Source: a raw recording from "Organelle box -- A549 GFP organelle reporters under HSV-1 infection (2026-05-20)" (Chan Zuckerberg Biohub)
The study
Live human A549 lung adenocarcinoma cells, each well carrying one GFP-tagged organelle marker, were left uninfected or infected with mCherry-tagged herpes simplex virus 1 at MOI 3 and imaged on a spinning-disk confocal. The marker here is RPL36, for ribosomes. With it, 9 uninfected fields (well A5) and 16 infected fields (well B5) were filmed.

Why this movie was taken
It is one uninfected control field, for comparison with the infected well; nobody chose it for what it shows. Top left, GFP-RPL36, a maximum projection that may not span the cells' whole depth; top right, label-free phase, one plane; bottom left, the virus's mCherry channel, one plane (no virus was added here); bottom right, Hoechst (DNA), one plane. There are 8 frames, every 3 h from 0 to 21 h, counted from virus addition to the infected wells; 0.349 µm per pixel. Cells can move, divide or detach unseen between frames. Fluorescence is reduced in size and shown at fixed contrast with gamma 0.7; the brightest parts can saturate. Bleaching, drift and focus are uncorrected. Fields of one well may overlap and are not independent replicates.

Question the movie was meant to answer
Without virus, how do the ribosome reporter, the nuclei and the cells look over 21 h, and what, if anything, changes?

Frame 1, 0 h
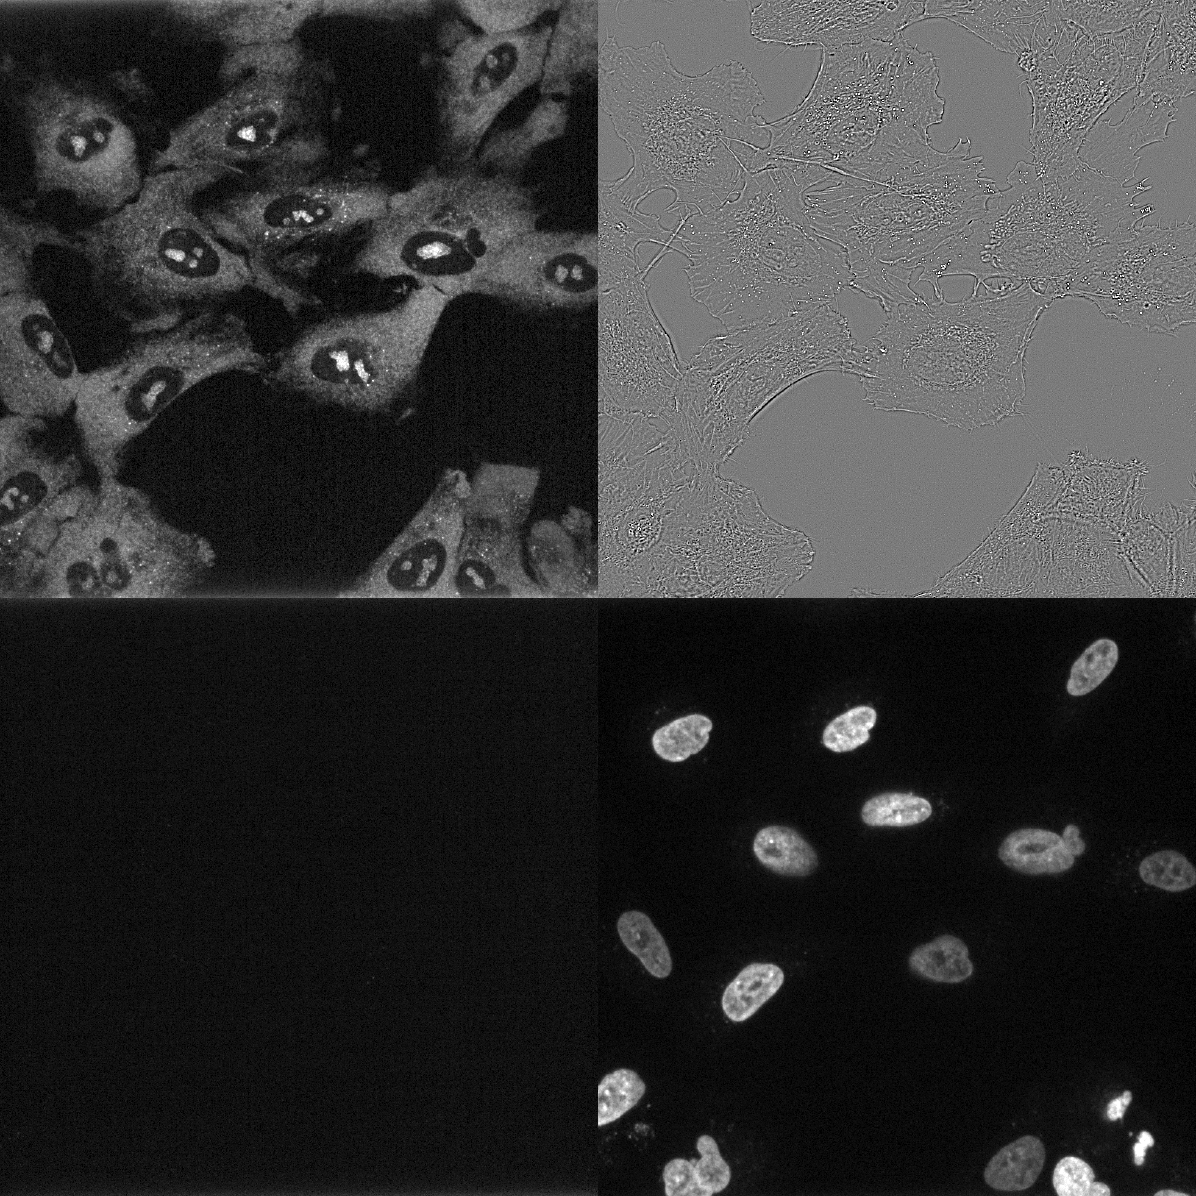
RPL36 is a protein of the large (60S) ribosomal subunit. It is made in the cytoplasm, imported into the nucleus and built into pre-60S particles in nucleoli, which are then exported to join translating ribosomes. GFP-RPL36 can therefore report both ends of this pathway, although its signal cannot separate assembled ribosomes from free protein or measure translation. HSV-1 is known to remodel the nucleus and redirect host protein synthesis, so these uninfected A549 cells show what the reporter and nuclei do without virus.

At 0 h the pathway looks normally compartmentalised. GFP-RPL36 fills the cytoplasm diffusely, concentrates in one to several irregular nucleoli per nucleus and is sparse in the nucleoplasm; the larger nucleoli match DNA-poor holes in Hoechst. Some cells also carry small perinuclear GFP puncta of unknown identity. The cells are spread and subconfluent, with thin lamellae bordering open substrate, and the virus channel is at background, as expected.

Most nuclei are smooth interphase ovals, but one has a lobed bud and another is multilobed, irregularities common in cancer lines. Near the lower right, two small, compact, bright DNA masses without obvious nucleoli are probably sister chromatids in late division, though dying, pyknotic nuclei remain possible; the next frame may help decide.

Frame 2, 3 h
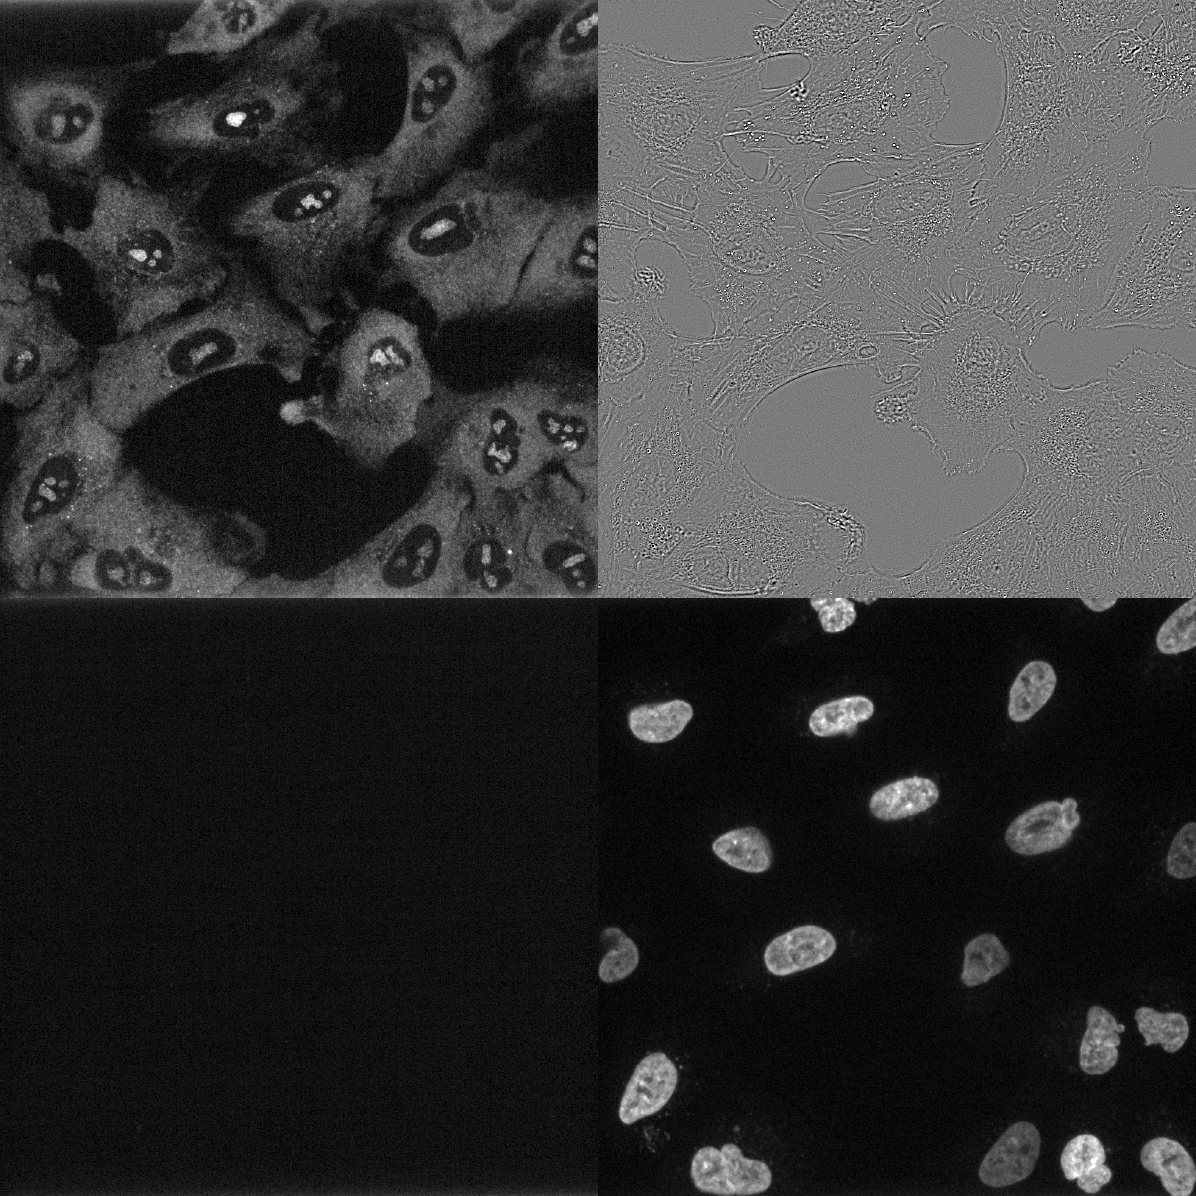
The dividing cell appears to have finished mitosis and rebuilt its nuclei. Near where the two compact DNA masses lay, two neighbouring, lobed nuclei now have decondensed chromatin and several GFP-RPL36-rich nucleoli each. This favours sister chromatids over pyknosis, although the 3 h gap leaves their identity inferred. Nucleoli normally disassemble in mitosis and re-form as rDNA transcription resumes, so ribosomal protein import and pre-60S assembly have probably restarted here. One daughter carries a small DNA bleb, perhaps from imperfect segregation or nuclear reassembly.

The other cells are migrating and spreading. Cells at the lower right have extended into the open substrate, while the central cell has shifted and leaves a blunt, GFP-filled process, probably a retracting tail. The budded nucleus persists, so that shape is not a brief mitotic state.

GFP-RPL36 stays cytoplasmic and nucleolar. A few nucleoli look dimmer, but bleaching or focus could account for that. The virus channel remains at background.

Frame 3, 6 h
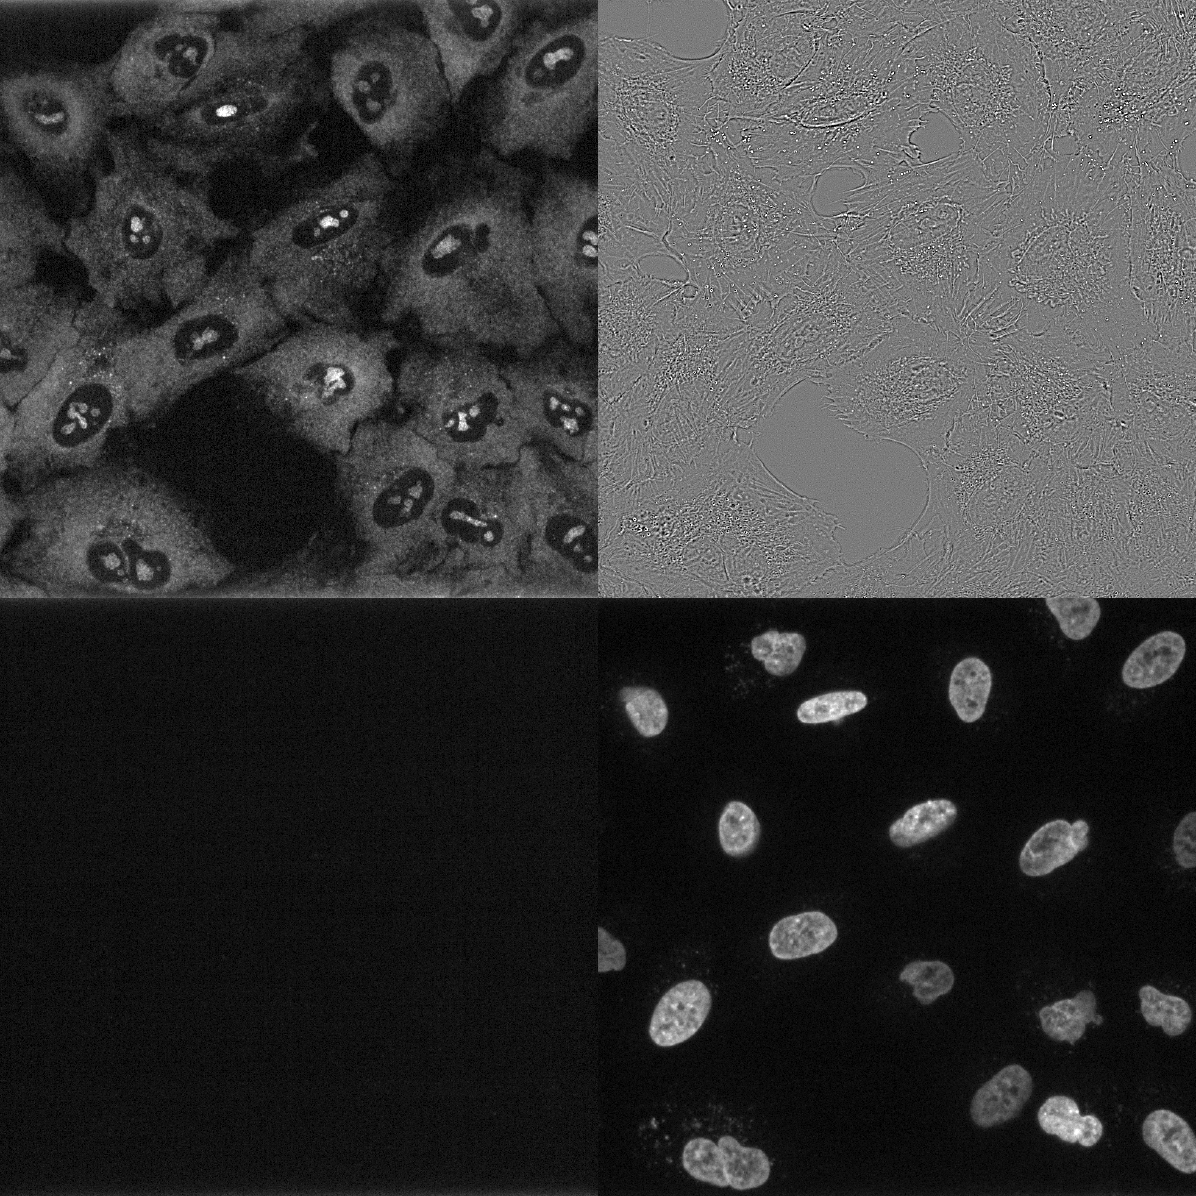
The cells are closing the open substrate by migrating and spreading, with no visible division; bare area has fallen from about 13% to 5% of the field since 3 h. The lower-right group has advanced upward and filled the gap beneath the budded-nucleus cell, and together with the central cell it is narrowing the remaining gap. The lower-left cell with the lobed nucleus contributes little there: the ruffled edge it had at 3 h is gone, and its border now lies at or slightly behind its earlier position, so closure is one-sided. The central cell's blunt process is gone, and its body and nucleus have moved toward that side, so my "retracting tail" reading is weaker: it may have been a temporary protrusion, or the cell reversed direction.

Nuclei deform as the cells move. The central nucleus is now notched, and the nucleus with the brightest nucleolus is narrower, probably squeezed by cytoskeletal tension or neighbours, although one plane also samples tilt. Both presumed daughters remain lobed, and the DNA bleb persists, so these shapes outlast early nuclear reassembly.

GFP-RPL36 keeps its cytoplasmic and nucleolar distribution, consistent with continued 60S assembly. Cytoplasm around the nuclei is about as bright as at 3 h, though dimmer than at 0 h; spreading, focus or bleaching could explain that early drop. The virus channel is unchanged.

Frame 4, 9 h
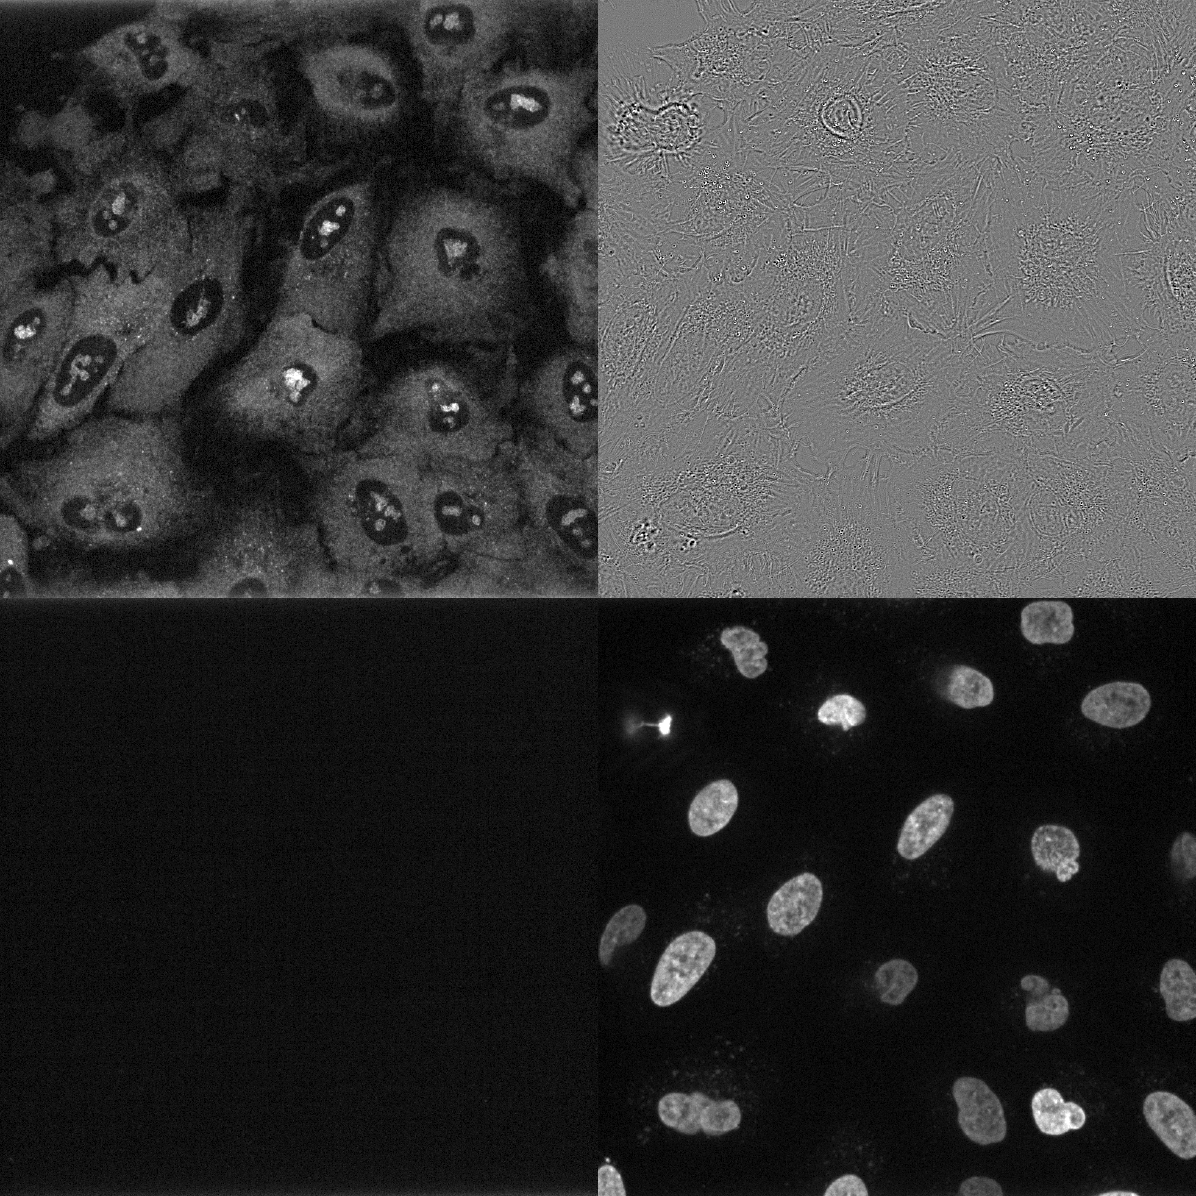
A second cell is dividing, and its chromosomes have not separated cleanly. At the upper left, near where an interphase nucleus lay at 6 h, a rounded, waisted cell holds a compact, very bright DNA mass joined by a thin DNA thread to a second, out-of-focus mass. This is most likely late anaphase or telophase with a chromatin bridge, from unresolved sister DNA or a dicentric chromosome. Its GFP-RPL36 is diffuse, with no clear nucleoli, as expected in mitosis. Apoptosis would fit the bright DNA but not the paired, bridged masses.

A cell cut by the right edge may also be in mitosis: it has pulled away from its neighbour, looks thick in phase and shows none of the bright nucleoli it had at 6 h, though its DNA is out of focus. The neighbour that had the brightest nucleolus now has a compact, bright nucleus, a thicker-looking body, and only about a tenth of its earlier nucleolar GFP-RPL36. It may be entering mitosis; part of the change could be a shift in height.

Elsewhere, cells have closed the central gap, partly by entry from below; only thin, weakly fluorescent lamellae cover parts of it. Nuclear lobes persist but are rearranging: one presumed daughter's side lobe is now almost separate. Most interphase cells keep nucleolar GFP-RPL36; the virus channel is unchanged.

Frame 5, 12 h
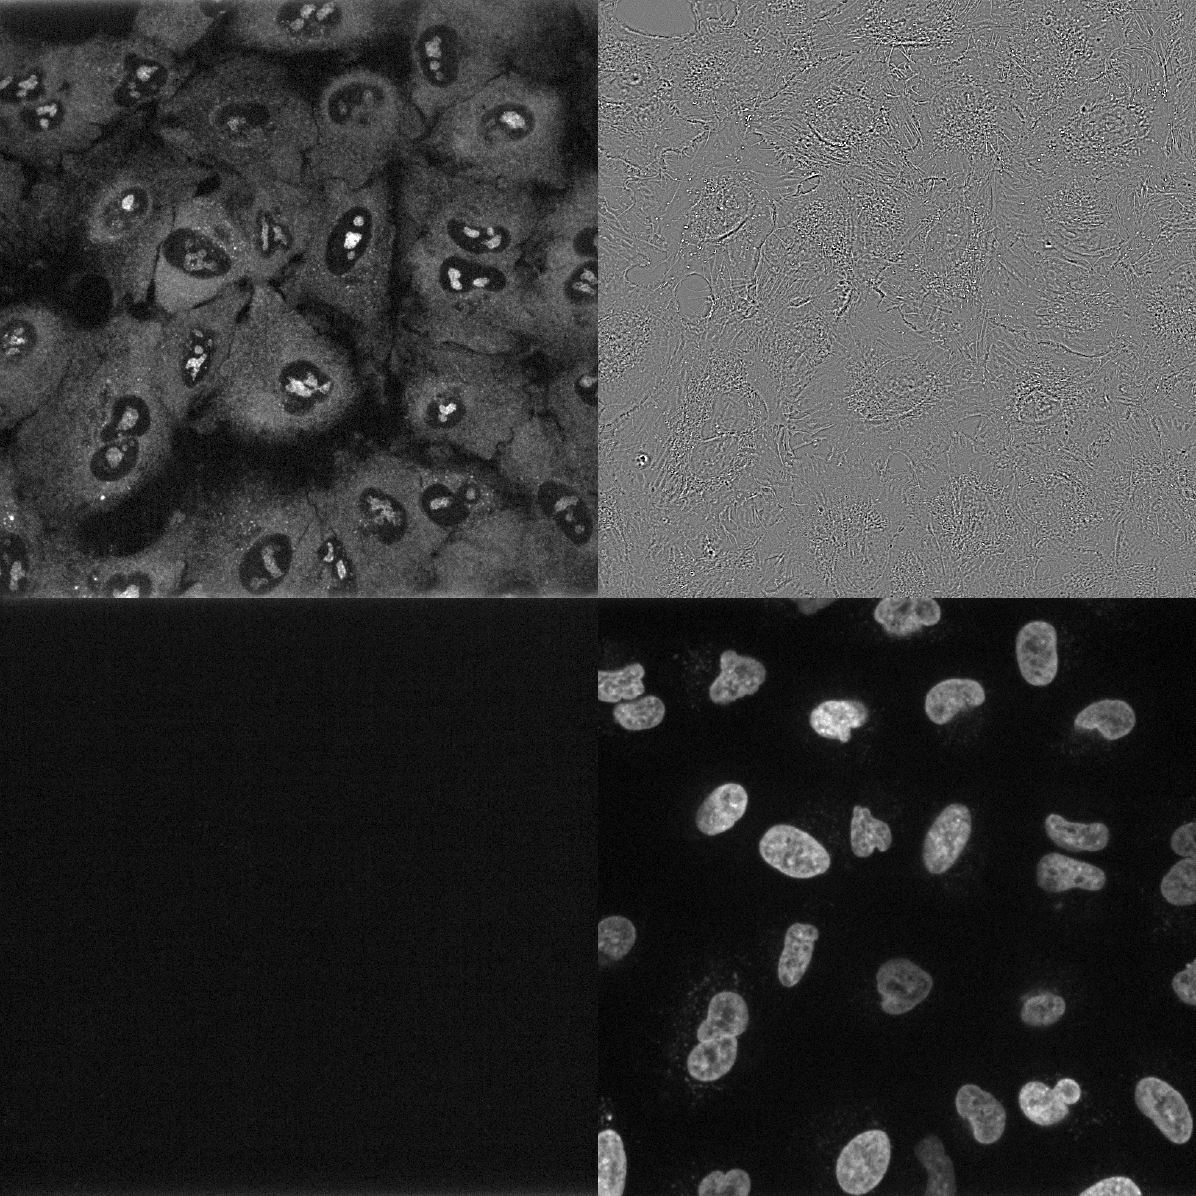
The population is proliferating: four new pairs of nuclei suggest up to four divisions completed by 12 h. Where the bridged mitosis was, two adjacent nuclei have decondensed chromatin and GFP-RPL36-rich nucleoli, so ribosome assembly has probably resumed. No DNA thread remains visible in this plane. The bridge may have resolved or broken; the daughters could also share one cytoplasm, since no boundary is clear. The budded nucleus has given way to two parallel, nucleolated nuclei, probably its daughters, so the bud did not block mitosis. At the right edge, where a rounded cell without visible nucleoli lay at 9 h, two touching nucleolated nuclei now sit, which fits a completed mitosis. Left of centre, one of two large ovals seems to have been replaced by two small, lobed nuclei, but they lie apart and migration makes this lineage less certain.

The compact, bright nucleus remains in interphase, notched and with dim nucleoli. That weakens my mitotic-entry reading, because prophase should have ended within 3 h. Near the lower right, a nuclear lobe has almost pinched off, resembling a forming micronucleus. The virus channel remains at background.

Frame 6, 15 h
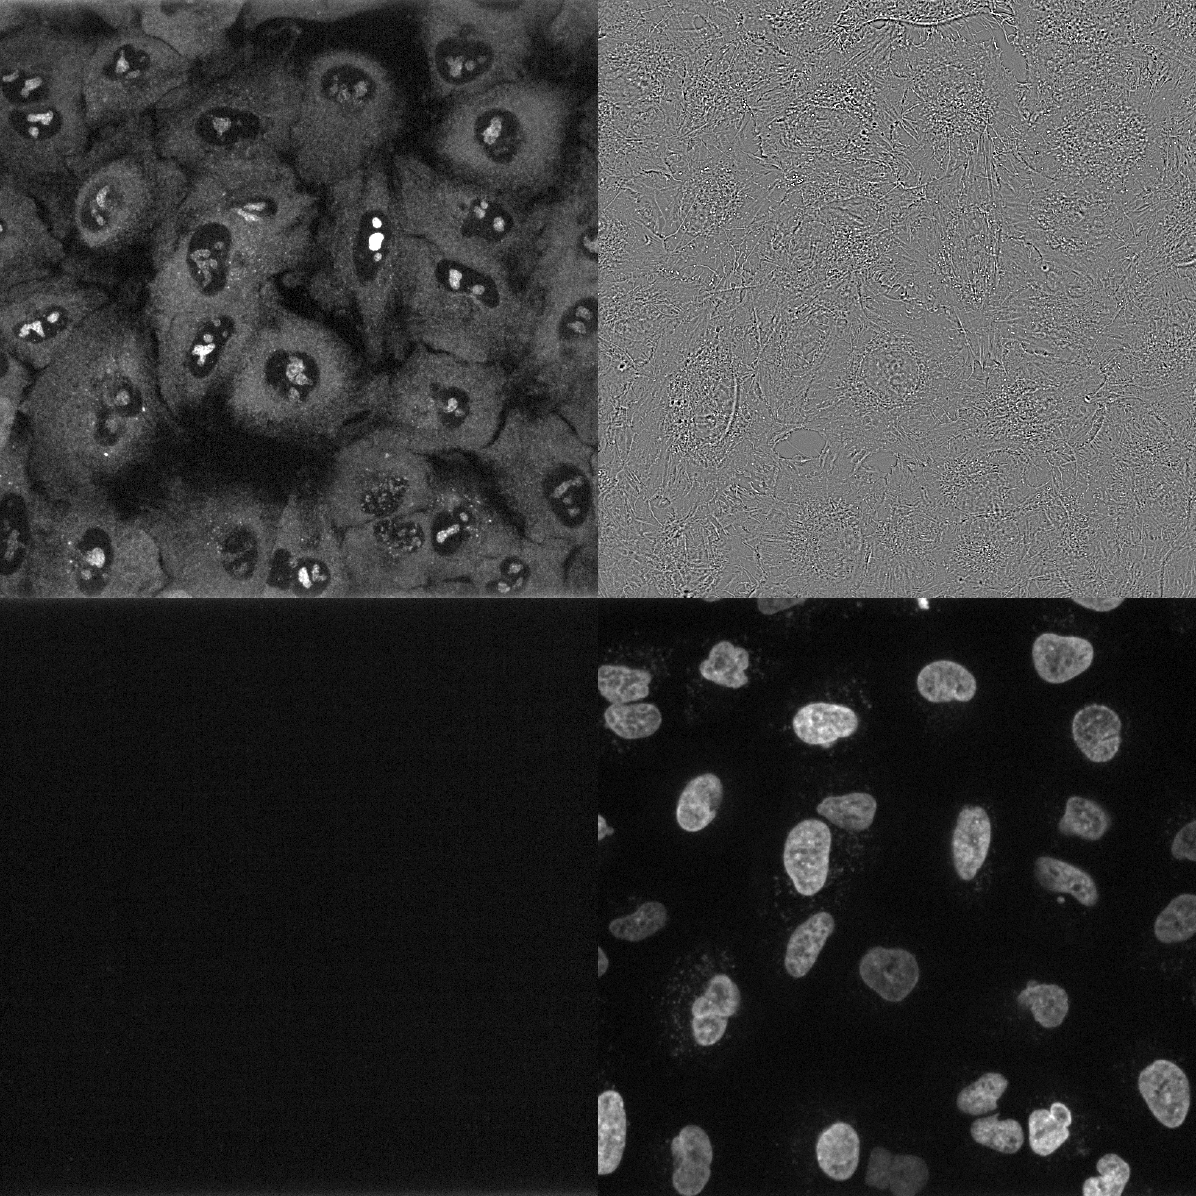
Another division has finished since 12 h, and its daughters are rebuilding their nucleoli. Near the lower right, two adjacent nuclei replace one interphase nucleus. Both have decondensed chromatin but many small GFP-RPL36 foci instead of a few large nucleoli, as expected soon after mitosis, when small nucleolar bodies form and later fuse. This probably catches ribosome assembly restarting earlier than in the previous pairs.

The budded nucleus's presumed daughters have moved apart and rotated. A small DNA body beside the lower one, barely visible at 12 h, is now clearer and is probably a micronucleus from missegregated DNA. The nearly pinched-off lobe nearby still touches its nucleus, so separation remains unproven.

The compact, bright nucleus has smoothed and enlarged by about a third since 12 h, further weakening mitotic entry. Its nucleolus has barely recovered, with roughly a fifth of the GFP-RPL36 it held at 6 h, so the loss is lasting. Less RPL36 may be entering or staying in its nucleolus; the cause is unknown. A narrowed neighbour has brighter nucleoli, perhaps from more RPL36 or simply compaction. At the upper edge, a cut-off bright DNA mass could be mitotic or dying. The virus channel remains at background.

